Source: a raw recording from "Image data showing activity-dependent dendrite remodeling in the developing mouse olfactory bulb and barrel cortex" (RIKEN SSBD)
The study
Two-photon calcium imaging of the mouse olfactory bulb in the first postnatal week, when mitral cells prune their primary dendrites to a single glomerulus. The collection includes recordings without stimulus and amyl acetate trials at P6 in control pups or pups whose olfactory sensory neurons express tetanus toxin light chain.

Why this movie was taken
It is one of the control odour trials, in a living P6 pup without the toxin; wakefulness is not recorded. GCaMP6f is in mitral/tufted cells (dendrites; glomerular layer inferred). Amyl acetate vapour (1/1000 per archive, 1 in 100 per file name) was given for some tens of seconds, at unknown times and an unknown number of times. Top: fluorescence, grey. Bottom: dF/F of the same field, black (0 or less) to pale yellow (0.3 or more), against a running 120 s median, which can hide slow or sustained changes. The strip is 509 x 16 µm, too thin for whole glomeruli; 0.663 µm per pixel. 583 frames, 1.029 s apart, each a mean of 32 scans, 0 to 600 s. No motion or bleaching correction: movement and focus drift alter both panels, and fine speckle is noise.

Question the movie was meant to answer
Does the calcium signal change along this strip during the trial, and if so where, when and how synchronously?

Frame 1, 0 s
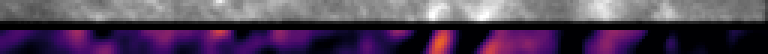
Mitral and tufted cells are the output neurons of the olfactory bulb, and this strip crosses what are probably their dendrites in the glomerular layer. Olfactory sensory axons sharing one receptor type converge on a glomerulus and release glutamate onto these dendrites; the resulting depolarisation and calcium entry brighten GCaMP6f. Dendrites sharing a glomerulus also excite one another, whereas local interneurons restrain them. At P6 many mitral cells are still pruning, or have just pruned, their primary dendrites to a single glomerulus, and other work implicates activity in this selection. Amyl acetate tests which dendrites the intact sensory input can drive, and whether neighbours respond together.

At the start, the dendrites are not uniform. Two bright profiles about 30 µm apart, and a third roughly 80 µm further on, stand out from diffuse neuropil, probably because they hold more indicator, more dendrite or more calcium. The first has the highest dF/F, around 0.2, with weaker patches elsewhere and none along much of the far end. This could be ongoing spontaneous activity, but slanted positive bands beside dark gaps would also arise if tissue sat slightly displaced from its later position. One frame cannot separate these, nor show that odour is present.

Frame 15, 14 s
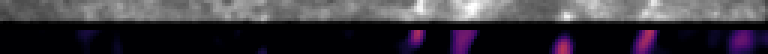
The bulb tissue is shifting beneath the scan, and this explains most of the change on the bright dendritic profiles without a calcium response. Between about 5 and 12 s the profiles slide together by roughly 10 µm, keeping nearly the same spacing, then slip slightly back by 14 s. Dendrites cannot remodel in concert this fast, so a whole-tissue displacement is likely, perhaps from pup movement or slow brain shift.

The dF/F follows: positive bands lie on one side of the profiles at first, almost vanish at 7 s, then reappear on the other side, as expected when tissue crosses its median position. A compact spot, perhaps a dendrite in cross-section, enters from the strip's edge at about 7 s, so the tissue also moves sideways or in depth; its dF/F need not mean firing. The strong dF/F on the first profile at 0 s was thus probably mostly displacement. The fainter glow over the rest of the field, however, fades by about 4 s while the profiles are still in place, so it could be the tail of a calcium event or merely brightness settling at the start. No odour response can be identified.

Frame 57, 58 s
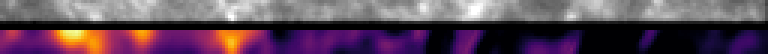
Dendrites across one end of the strip now show a strong calcium rise, the first change that displacement does not readily explain. GCaMP6f brightens over roughly 180 µm from about 54 s, holds at an intermediate level, then jumps within about 1 s to peaks near or above 0.3 dF/F at 57 to 58 s, about 45 to 60 µm apart on a diffuse rise. The bright profiles outside this zone stay almost in place, so calcium entry into mitral/tufted dendrites is the likeliest cause.

The hot spots may be dendrites or tufts with stronger drive, and the diffuse part finer branches. Sensory input could recruit them together, but so could the dendrites' own glutamate, which in other work generates glomerulus-sized spontaneous patches within the bulb at this age (PMC11873734). The domain may span more than one glomerulus.

A weaker, different pattern came earlier. From about 32 to 38 s, with the tissue nearly still, neuropil roughly 100 to 250 µm from that end brightened while the strongest spot of the later burst stayed dark, and a broad diffuse profile in the other half flashed to about 0.2 at 33 to 34 s. The latter flashed again, without the neuropil, at 52 to 53 s. In another trial of this pup, other dendrites began a large response at 31 s, so the 32 s event could be odour-evoked if the schedule was shared.

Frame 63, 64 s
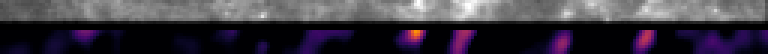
The calcium rise in the active dendrites is ending, with the diffuse neuropil and hot spots falling from their 58 s level to near baseline by 63 s. Most of the fall comes while the bright profiles outside the domain hold position, which supports the earlier reading of a real calcium event. GCaMP6f itself usually decays in about a second or less, so the slower fade probably reflects input or firing that tapers off as calcium is cleared.

The decline is uneven. Two hot spots weaken sharply within a second or two, whereas the one nearest the strip's end stays high until about 61 s, so these dendrites share an episode but probably not identical drive. Ending within seconds fits a spontaneous burst or an adapting odour response.

At 63 to 64 s, the other bright profiles slip about 3 to 6 µm toward the fading domain and new compact spots appear. Their sharp dF/F bands, even the strongest, are therefore probably mainly displacement.

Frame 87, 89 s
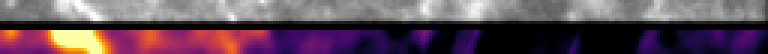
The same end of the dendritic field has fired again, more strongly, after about 20 s of near silence. From 64 to 85 s its mitral/tufted dendrites stayed near baseline, while the steady dF/F bands elsewhere fit tissue held in its displaced position. Between 85 and 89 s, GCaMP6f rises across about 180 µm, with peaks roughly 45 to 55 µm apart, as in the 58 s episode. One slanted, probably dendritic profile exceeds the 0.3 display ceiling, so its true peak is unknown.

Profiles outside the domain slip about 5 µm back away from it as their bands fade. That movement may sharpen the brightest profile, but cannot readily explain such a broad brightening. The repeat, about 30 s after the first, points to a recurrently co-activated group, probably bound by mutual glutamate excitation between its dendrites, with or without a shared sensory trigger. In other work, such dendrodendritic transmission generates spontaneous bulb activity at this age even in the isolated bulb (PMC11873734). The activity falls off steeply beyond the domain, so recruitment is selective. Repeated odour delivery or spontaneous bursting could both produce it.

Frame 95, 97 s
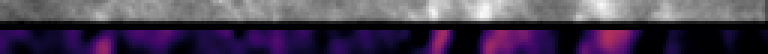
The second episode is ending: the co-active mitral/tufted dendrites fall to about a fifth of their peak by 97 s, probably as synaptic drive and firing taper and calcium is pumped out. Most of the fall, from 90 to 93 s, begins while profiles outside the domain have moved only about 2 µm, so movement is unlikely to explain it.

The dendrites do not decay in step. The strongest, slanted profile drops from above the display ceiling to about 0.2 dF/F by 92 s, while a hot spot roughly 100 µm away holds or slightly rises before fading by 93 s. As in the first episode, they share an event but probably not identical drive or inhibition. The slanted profile still stands near 0.1 at 97 s, so some input or calcium lingers there.

Elsewhere, the tissue slips another 5 to 9 µm away from the domain by 96 s, leaving sharp bands beside dark gaps, probably mostly displacement. The broader patch in the other half could hide a small calcium rise, but the activity has not clearly spread there.

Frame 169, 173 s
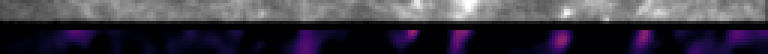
The recurrent mitral/tufted dendrites stay quiet for over a minute, then fire a third, very short burst at 168 s. The tail of the second episode is gone by about 101 s, and only a weak rise follows at 145 s. At 168 s GCaMP6f rises within about 1 s across some 170 µm, with the slanted dendrite reaching 0.3 dF/F and the usual peaks beyond it, then drops to about 0.1 a second later. Profiles outside move only about 1 to 2 µm, so a brief synchronous volley is likely. Weaker patches to 172 s, including beside the first bright profile outside, overlap a further slip.

From 151 to 156 s a different, fainter pattern appears with the tissue almost still. Neuropil roughly 110 and 210 µm along brightens to about 0.1 to 0.15, and the diffuse third profile flashes at 154 s, while the slanted dendrite stays dark. This repeats the 32 s event 120 s later. Dendrites in another trial of this pup also responded at about 31 and 152 s, so odour is a good candidate cause, if the schedule was shared.

Elsewhere the profiles keep high dF/F until about 130 s, then lose it as they slip about 5 µm toward the domain, which favours displacement.

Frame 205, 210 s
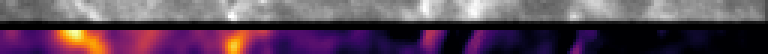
The same group of mitral/tufted dendrites has fired strongly again, about 40 s after its brief burst at 168 s. Apart from a weak rise around 180 s, they stay near baseline through 204 s. By 210 s, GCaMP6f rises across about 180 µm, with a fainter spread beyond. The slanted dendritic profile again reaches 0.3 dF/F or more, with other peaks some 45 and 100 µm away. This recurring pattern supports mutual excitation within a selective group, perhaps triggered by shared input. The uneven gaps fit irregular spontaneous bursting more readily than regular odour delivery, but do not exclude it.

Profiles outside the domain slip about 4 to 6 µm away as it brightens, as during the 89 s episode. That can distort the sharp peaks, but hardly the diffuse rise; pup movement may accompany some bursts.

In the other half, steady bands fit displaced tissue. One patch beside a compact profile at 198 s appears without obvious slippage and is gone by 204 s, possibly a brief local calcium event.

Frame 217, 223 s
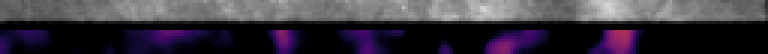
The burst is ending: the co-active mitral/tufted dendrites return almost to baseline by 219 s, about 9 s after the 210 s peak, probably as synaptic drive tapers and calcium is cleared. The slanted profile falls from about 0.3 to 0.2 dF/F by 212 s, while diffuse neuropil stays raised until about 216 s.

The decay is again uneven. The hot spot about 100 µm from the slanted profile now drops first, whereas after the second episode it outlasted that profile, so the order does not seem fixed. Another spot, nearly 30 µm beyond it, is strongest at 216 s. Tissue slips 6 to 9 µm away from the domain during the decay, so local differences are less secure than the broad fall.

In the other half, the diffuse third profile flashes to above 0.2 at 213 s, and a patch roughly 50 µm wide nearer the two bright profiles brightens at 214 s and shrinks by 216 s. Both may be brief, delayed recruitment of dendrites outside the group, though movement could contribute. The bands persisting there are probably mainly displacement.

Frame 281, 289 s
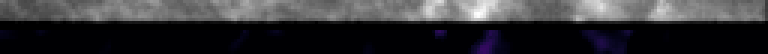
The recurrent mitral/tufted dendrites fire another strong, short burst at 235 to 238 s. They are near baseline at 234 s; by 236 s GCaMP6f is raised across about 190 µm with the slanted dendrite near 0.3 dF/F. After a partial dip, it and a spot about 50 µm away reach the ceiling at 238 s, then fall to near baseline within about 1 s. Profiles outside jitter by 2 to 3 µm, too little to explain so broad a rise. Weak patches linger to about 250 s, perhaps partial recruitment after the burst.

A fainter, different set follows at 272 to 278 s. The diffuse third profile flashes above 0.3 at 272 s and stays raised, while patches near 120 and 210 µm brighten weakly and the slanted dendrite stays silent. Profiles move only about 1 to 3 µm, so calcium is likely. This is the third such event, at 120 s spacing after 32 and 152 s, and dendrites in another trial of this pup responded at all three times. An odour-evoked response is therefore plausible.

The bands at 267 s are probably displacement: between 244 and 267 s the tissue slides about 10 to 12 µm toward the domain, then slips back by 277 s. By 289 s almost the whole field is near baseline.

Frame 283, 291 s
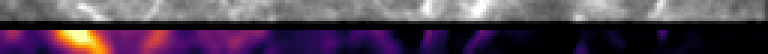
The same selective group of mitral/tufted dendrites has fired again, a strong burst starting from near baseline. Between 289 and 290 s, GCaMP6f rises together across about 180 µm, with three peaks roughly 50 µm apart. No order of recruitment is visible within about 1 s. Such synchrony fits a common trigger, sensory or from within the bulb, spread by mutual dendritic excitation. Profiles outside the domain shift only about 2 to 3 µm, so displacement cannot readily explain this broad rise.

The dendrites then diverge. The slanted profile climbs from about 0.2 dF/F past the 0.3 ceiling by 291 s, while the other two hot spots level off or weaken slightly, so its drive is probably stronger or longer-lasting. A fainter rise reaches beyond the domain, and one bright profile there flares briefly at 290 s, which could be weak recruitment or slight movement; the far end stays quiet. The burst trails the 272 s event by about 17 s and earlier bursts kept no fixed delay, so it is probably not a direct odour response.

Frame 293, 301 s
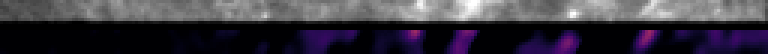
The burst is ending: the co-active mitral/tufted dendrites return to baseline by 299 s, about 9 s after onset, as in earlier episodes. The decline is uneven. The slanted profile drops from above the 0.3 ceiling by 293 s, pauses until 294 s, then falls fastest from 296 to 298 s. GCaMP6f alone would usually decay faster, so firing or synaptic input probably continues during the pause before calcium is cleared.

At 293 s, as that profile weakens, a hot spot about 120 µm away brightens and a weak, diffuse rise extends roughly 80 µm beyond the usual domain. The profiles outside move less than about 2 µm then, so late recruitment through lateral excitation or weaker shared input is plausible. The spread retreats by 296 s without engaging the far end.

At 301 s, those outside profiles have slipped about 5 µm toward the now-silent domain, mostly since 299 s. Their sharp dF/F bands are probably displacement; a patch about 35 µm wide at 298 s, gone by 299 s, remains ambiguous.

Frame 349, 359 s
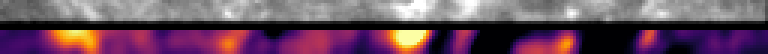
The selective group of mitral/tufted dendrites fires twice more, and the second time the activity clearly reaches beyond its usual domain. A moderate burst at 312 to 316 s peaks near 0.2 dF/F, with the hot spot about 100 µm from the slanted dendrite at least as bright as it, so the slanted dendrite does not always lead. Profiles outside move only about 2 to 3 µm then. A weak rise at 330 s may be partial recruitment.

The group is near baseline at 349 s; by 359 s GCaMP6f is raised across about 240 µm, with the slanted profile near 0.3 dF/F and weaker peaks along the domain. One of the two bright profiles outside the domain now exceeds the 0.3 ceiling and visibly broadens, while its neighbour about 30 µm away barely changes. Profiles there move only about 1 to 3 µm, so calcium entry is likely. These adjacent dendrites probably receive different input, perhaps from separate glomeruli, and a patch roughly 35 µm wide further on may also be recruited. Stronger shared input or a wider spontaneous burst could explain this.

The sharp bands at 339 to 349 s follow a 7 to 8 µm slip toward the domain and are probably displacement.

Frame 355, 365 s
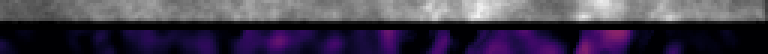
The wider burst is ending, and the dendrites recruited outside the usual domain drop out first. The flaring bright profile falls from above 0.3 dF/F to a narrow remnant near 0.2 within about 1 s, while its surroundings slip only 2 to 3 µm. This supports a brief calcium transient, short enough for GCaMP6f decay alone to set the fall once input stops. The remaining edge is probably partly displacement.

Within the domain, mitral/tufted dendrites stay active longer. The slanted profile weakens until 362 s, rises slightly at 363 s, and the group reaches near baseline only at 365 s, most abruptly in the last second. Continued or renewed shared input probably sustains it, although small movements could produce the rebound. Outlying dendrites therefore seem to join only briefly.

Altogether, the tissue slips 7 to 8 µm away from the domain, and new diffuse bright structure appears in the other half. Weak signals remaining there at 365 s are probably mainly displacement or focus change.

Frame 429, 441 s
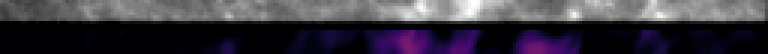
Dendrites outside the recurrent group become active at 441 s, about 5 s after that group ended a strong burst. From 431 to 436 s GCaMP6f rose across about 170 µm, with the slanted dendrite above 0.3 dF/F and a fainter spread beyond. The first bright profile outside joined from 432 s and stayed raised until 439 s, after the group fell silent at 437 s. At 441 s a weak rise near 0.1 covers a patch roughly 75 µm wide across the two bright profiles, and another about 45 µm wide some 85 µm further on. The tissue barely moved throughout, so calcium entry is the likeliest cause. The outside dendrites outlast the group, so separate drive or release from inhibition are both possible.

Earlier, the recurrent group also fired moderately at 379 to 386 s, a burst blurred by tissue jitter of several micrometres. At 392 to 396 s the diffuse third profile then flashed twice above the ceiling while the slanted dendrite stayed quiet. This is 120 s after the 272 s event, and dendrites in another trial of this pup responded at 392 s too, so it may be odour-evoked. The steadier bands on the two bright profiles then are probably displacement, fading as the tissue slips about 7 µm toward the domain by 429 s.

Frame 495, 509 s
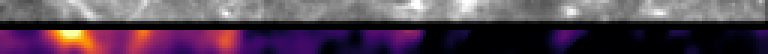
The recurrent group of mitral/tufted dendrites fires strongly again by 509 s, after a run of smaller events rather than silence. GCaMP6f rises from baseline within about 1 s across about 160 µm, with a fainter extension beyond and the same three-peak pattern, spaced roughly 47 and 54 µm. The slanted dendrite passes the 0.3 ceiling, and a second thin oblique process stands out as it brightens. Profiles outside shift by only about 3 µm or less, so calcium entry is likely, probably from a common trigger spread by mutual excitation.

Before this, the group rose partially at 448 s, for about 2 s at 461 s with the slanted dendrite near 0.2 dF/F, and more weakly at 469 s and 494 to 497 s. The same dendrites stand out each time, so recruitment is graded in strength rather than all-or-none.

The activity outside the group at 441 s sharpens into a flare of the first bright profile, reaching about 0.27 at 442 to 443 s while its neighbour stays low. It fades by about 447 s with the tissue held in one position, supporting a brief, local calcium event. Tissue later drifts about 5 µm away from the domain and back by 480 s, so weak outside bands remain uncertain.

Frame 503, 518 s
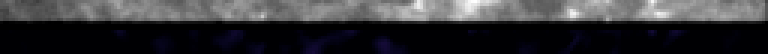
The mitral/tufted dendrites of the recurrent group stop firing abruptly, and a different set becomes active just as they fall silent. The slanted dendrite drops from above the 0.3 ceiling to about 0.17 dF/F within roughly 1 s and is near baseline by 512 s. That is close to GCaMP6f's own decay and as abrupt as after the 168 s burst, so its drive probably ended sharply rather than tapering.

At 512 s the first bright profile outside the domain flares to about 0.25, while its neighbour barely responds, as at 359 and 443 s. Diffuse neuropil about 155 µm from the slanted dendrite then rises until 514 s, with weaker patches nearer the domain and another some 80 µm beyond the flaring profile. Profiles there shift only about 1 to 3 µm, so calcium entry is plausible. By 518 s the whole strip is near baseline.

This could be a handover, through lateral excitation or release from inhibition. Its timing suggests another cause: it begins 120 s after the 392 s event, as the same neuropil did near 32, 152 and 272 s, and when dendrites in another trial of this pup responded. Odour may thus have driven the second set, with the burst preceding it by chance.

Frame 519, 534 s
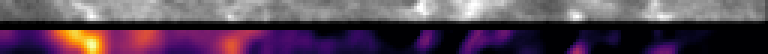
The recurrent group of mitral/tufted dendrites fires again about 23 s after its last burst, so the abrupt shutdown then did not leave it depressed for long. The group is near baseline at 531 s and already raised at 532 s; by 534 s GCaMP6f is up across about 170 µm, reaching the 0.3 ceiling in the slanted dendrite, with weaker peaks roughly 40 and 95 µm away and a fainter spread of some 80 µm beyond. Profiles outside shift only about 1 to 2 µm during this rise, so calcium entry is the likely cause. The whole domain switches on within about 1 s, consistent with a common trigger spread by mutual excitation. Earlier gaps between bursts ranged from roughly 20 to 80 s and kept no fixed relation to the 120 s-spaced events, so this rhythm looks more like irregular spontaneous bursting than odour delivery.

Outside the domain, bands appear on several profiles between 521 and 526 s as they slip 3 to 4 µm away from it, then hold steady, so they are probably displacement. A slight rise beside the first bright profile at 534 s could be weak recruitment.

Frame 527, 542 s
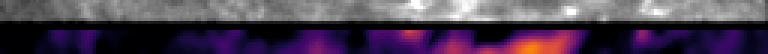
Dendrites outside the recurrent group become active as that group falls silent, much as they did after the burst at 431 to 436 s and near 512 s. In the recurrent group, the slanted dendrite drops from about 0.3 to 0.2 dF/F within about 1 s, lingers until 538 s, then nears baseline at 539 s. The diffuse neuropil fades earlier, so some firing or input probably persists in that dendrite.

At 539 s the first bright profile outside reaches about 0.2, slightly above its neighbour, with almost no movement. GCaMP6f also rises about 75 µm beyond it, near the patch active at 514 s, and strengthens to above 0.2 across some 40 µm by 542 s. Profiles slip about 3 to 5 µm toward the domain as this happens, so movement may shape the patch, but its breadth favours calcium entry. Delayed lateral excitation or release from inhibition could link the two sets. Separate input remains possible, because the delay has ranged from almost none to about 5 s and the 512 s case may have been odour-driven. Brief patches between them at 541 s may be displacement.

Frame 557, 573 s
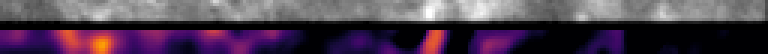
The order of recruitment reverses: dendrites outside the recurrent group become active before it, rather than as it falls silent. With the tissue held still, the narrow edge of the first bright profile flickers up to 0.3 dF/F from about 556 s, part of which may be baseline drift, then broadens into a clear flare at 563 to 566 s. A patch roughly 75 to 100 µm beyond strengthens to about 0.24 over the same seconds. The recurrent group is at baseline until 563 s and only weakly raised at 564 to 565 s. These dendrites therefore do not always need that group's preceding activity or release from its inhibition, which weakens the handover idea and favours separate or differently timed input.

At 566 s the recurrent mitral/tufted dendrites fire too, rising within about 1 s, with the slanted one above 0.3 and peaks about 40 and 90 µm away. Profiles outside have hardly moved at that onset, so calcium entry is likely. At 573 s the group is weaker but still active; the tissue has by then slipped about 10 µm away from the domain, which makes the sharp outside band probably mainly displacement.

Earlier, the patch at 542 s vanished by 543 s, with a fainter return at 545 s, supporting brief calcium events.

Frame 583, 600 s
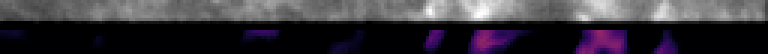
The recurrent mitral/tufted dendrites finish their last burst and stay quiet to the end. Their dF/F falls mostly to faint patches by 577 s and to baseline by 582 s, probably as shared input ends and calcium is cleared, and only weak flicker follows.

Outside the domain, a patch about 30 µm wide, roughly 115 µm beyond the first bright profile, strengthens to about 0.15 by 582 s and persists to 600 s. Earlier calcium events there lasted only seconds, so this plateau is probably mainly displaced or refocused tissue, although sustained calcium is possible. The first profile's band vanishes at 582 s as its baseline image dims, then partly returns, which also suggests a depth or sideways shift.

Over the trial, one dendritic group fired repeatedly and almost synchronously at irregular intervals, which looks spontaneous. A weaker, partly different set brightened near 32, 152, 272, 392 and 512 s. Its regular 120 s spacing, shared with another trial of this pup, makes it the best candidate for an odour response, but without a recorded odour schedule neither can be called evoked with certainty.

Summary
Olfactory sensory axons excite mitral/tufted dendrites with glutamate. The dendrites also excite one another, which in other work generates spontaneous activity within the neonatal bulb (PMC11873734), and interneurons limit their output; GCaMP6f reports the resulting calcium. Here one dendritic group, spanning about 160 to 190 µm at one end of the strip, fired eleven strong bursts (near 58, 89, 168, 210, 237, 291, 359, 433, 509, 534 and 566 s), smaller ones near 314, 382 and 461 s, and several weak ones. Its dendrites rose nearly together, then fell unevenly over about 1 to 14 s. Probably a common trigger, spread by mutual excitation, starts each burst, and tapering drive and calcium clearance end it. A fainter, partly different set brightened for about 5 s near 32, 152, 272, 392 and 512 s. Other dendrites joined at 359 s, followed the group at 437 to 443 and 539 to 542 s, and preceded it at 563 s. Tissue slips of several micrometres account for most sharp bands elsewhere, including those at 0, 97 and probably 600 s.

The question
Yes, calcium changes. The recurrent group shows broad rises with three peaks about 50 µm apart (291 and 509 s) while profiles outside barely move. Its whole domain switches on within about 1 s (168, 290 and 509 s), but its decay is staggered. Dendrites outside are only loosely synchronised with it. The fainter set repeats every 120 s, and dendrites in another trial of this pup responded strongly at the same five times, so this set is the likely odour response, if both trials shared a schedule. The main bursts keep no fixed relation to those times and look spontaneous. Odour times were not recorded and there is no blank trial, so neither reading is proven. Smaller signals remain uncertain because of movement, the running median could hide sustained ones, and a strip this thin cannot assign bursts to glomeruli.

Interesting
1. Odour may recruit different dendrites from those that dominate spontaneous bursting: the slanted dendrite stayed quiet at 33, 154, 273, 394 and 514 s. Fairly sure of the repeat (least at 392 s, when tissue was moving), less sure that odour is the cause. Recorded odour times, blank trials and a wider field would test it.

2. Two bright profiles about 30 µm apart respond differently: one flares at 359, 443, 512 and 563 s while its neighbour barely does. They may belong to different glomeruli, or differ in pruning stage. Moderately sure. Sparse labelling and volume imaging, then tracing each dendrite, would test this.

3. The slanted dendrite is usually strongest and often outlasts the diffuse neuropil, beyond GCaMP6f's usual decay. It may receive longer input or be more excitable, perhaps a winning dendrite during pruning. Moderately sure of the pattern, though not at 314 s; the pruning link is a guess. Imaging it with glutamate and calcium sensors, then over days, would test both.

